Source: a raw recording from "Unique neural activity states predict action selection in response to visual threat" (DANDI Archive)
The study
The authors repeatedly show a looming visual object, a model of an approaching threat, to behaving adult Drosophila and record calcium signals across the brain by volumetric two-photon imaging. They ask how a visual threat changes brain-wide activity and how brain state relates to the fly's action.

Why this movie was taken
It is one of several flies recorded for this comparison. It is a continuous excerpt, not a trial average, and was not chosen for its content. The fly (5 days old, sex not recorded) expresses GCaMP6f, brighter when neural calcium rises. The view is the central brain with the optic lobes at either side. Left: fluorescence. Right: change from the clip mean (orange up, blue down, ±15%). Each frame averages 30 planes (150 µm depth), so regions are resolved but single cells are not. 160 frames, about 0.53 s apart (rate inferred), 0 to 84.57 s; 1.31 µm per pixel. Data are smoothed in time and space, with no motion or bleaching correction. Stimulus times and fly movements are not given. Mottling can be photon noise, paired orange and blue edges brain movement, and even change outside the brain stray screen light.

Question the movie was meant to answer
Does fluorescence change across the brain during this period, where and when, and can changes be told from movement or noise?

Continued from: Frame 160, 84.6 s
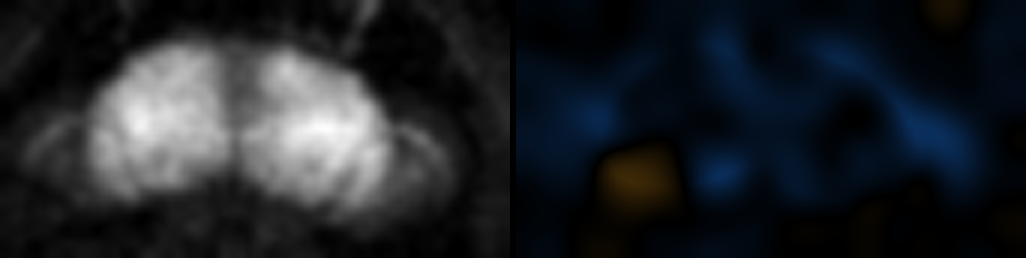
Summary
In flies, the optic lobes detect a looming object and pass the signal to central-brain neuropils and descending neurons, while walking raises activity across the brain (PMC6395010). GCaMP6f reports the resulting calcium, here as a depth average. The central brain rose broadly at 1.1 s, but movement probably contributed and the rise broke up by 4.3 s. A shared rise followed at 6.9 to 8.5 s. The clearest filled most of both hemispheres at 11.7 to 12.8 s, over 5% above the mean, and had mostly gone by 13.8 s, when a patch beside the midline of the first hemisphere stayed raised. From about 15 to 60 s, brain displacement of 1 to 2 µm shaped much of the signal, with opposite margins repeatedly exchanging rises and falls. Within that period both hemispheres fell together at 31.4 to 32.4 s, and the first hemisphere fell alone near 36 s and most strongly near 56 s. Both interiors fell at 64.9 to 67.0 s, to about 5% below the mean, and recovered unevenly around 68 s. The first hemisphere fell again from 71.3 s, joined fully by the second only from 73.9 to 77.1 s. After another short low near 80.8 s, the brain ended weakly and patchily below its mean. Less arousal or walking could explain the lows, but that is a guess.

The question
Partly. Fluorescence changes across the brain within about a second. The best candidates for calcium are the shared rise at 11.7 to 12.8 s and the low at 64.9 to 66.5 s, because they fill both interiors, lack a consistent opposing margin and come with under 0.5 µm of sideways displacement for most of their course. The low near 32 s is as large once slow drift is considered, but it grew from one margin while the brain moved about 1.5 µm. That near 76 s came with a change in fine texture that suggests a depth shift. Slow dimming, about 3% between the first and last quarters, favours early rises and late lows; it cannot cause the quick changes. Movement in depth is never excluded. Paired margins at 20.7 to 24.5 s and 81.9 to 82.4 s look like displacement. Isolated patches, as at 84.6 s, cannot be told from noise. In other flies of the study, averaged looms brighten lateral neuropil beside the optic lobes for about a second. The lateral rises here, near 23, 53 and 61 s, could be such responses, but nothing repeats clearly at the roughly 7.5 s loom spacing of those flies. Without stimulus times or fly movements, no change can be tied to looming or action.

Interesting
1. Neuropil beside the midline in the first hemisphere stays raised as lateral neuropil fades, near 3, 9 and 14 s, outlasting it by about a second. Local circuits might hold activity after a common drive stops. Confidence is low to moderate: it recurred, twice with little sideways displacement, but smoothing prolongs signals. Registered, plane-resolved imaging with a calcium-insensitive red marker would test it.

2. The two hemispheres enter lows together three times in the last 20 s, with uneven recoveries between. The fly may have moved into a quieter state, perhaps through neuromodulation. Confidence is low, since depth shifts and slow dimming contribute to the later ones. Longer recordings with walking measured and the red marker, then silencing of octopaminergic neurons, would test it.

3. The brain shifts repeatedly by up to about 1.7 µm, with margins reversing over seconds, and the first hemisphere's optic lobe brightens roughly every five seconds from 18.6 to 61.7 s. Walking, proboscis extension or gut movements could displace the brain, making motion a clue to behaviour. Displacement is well supported, the rhythm only suggestive, and the source unknown. Body video aligned with red-marker displacement would test it.

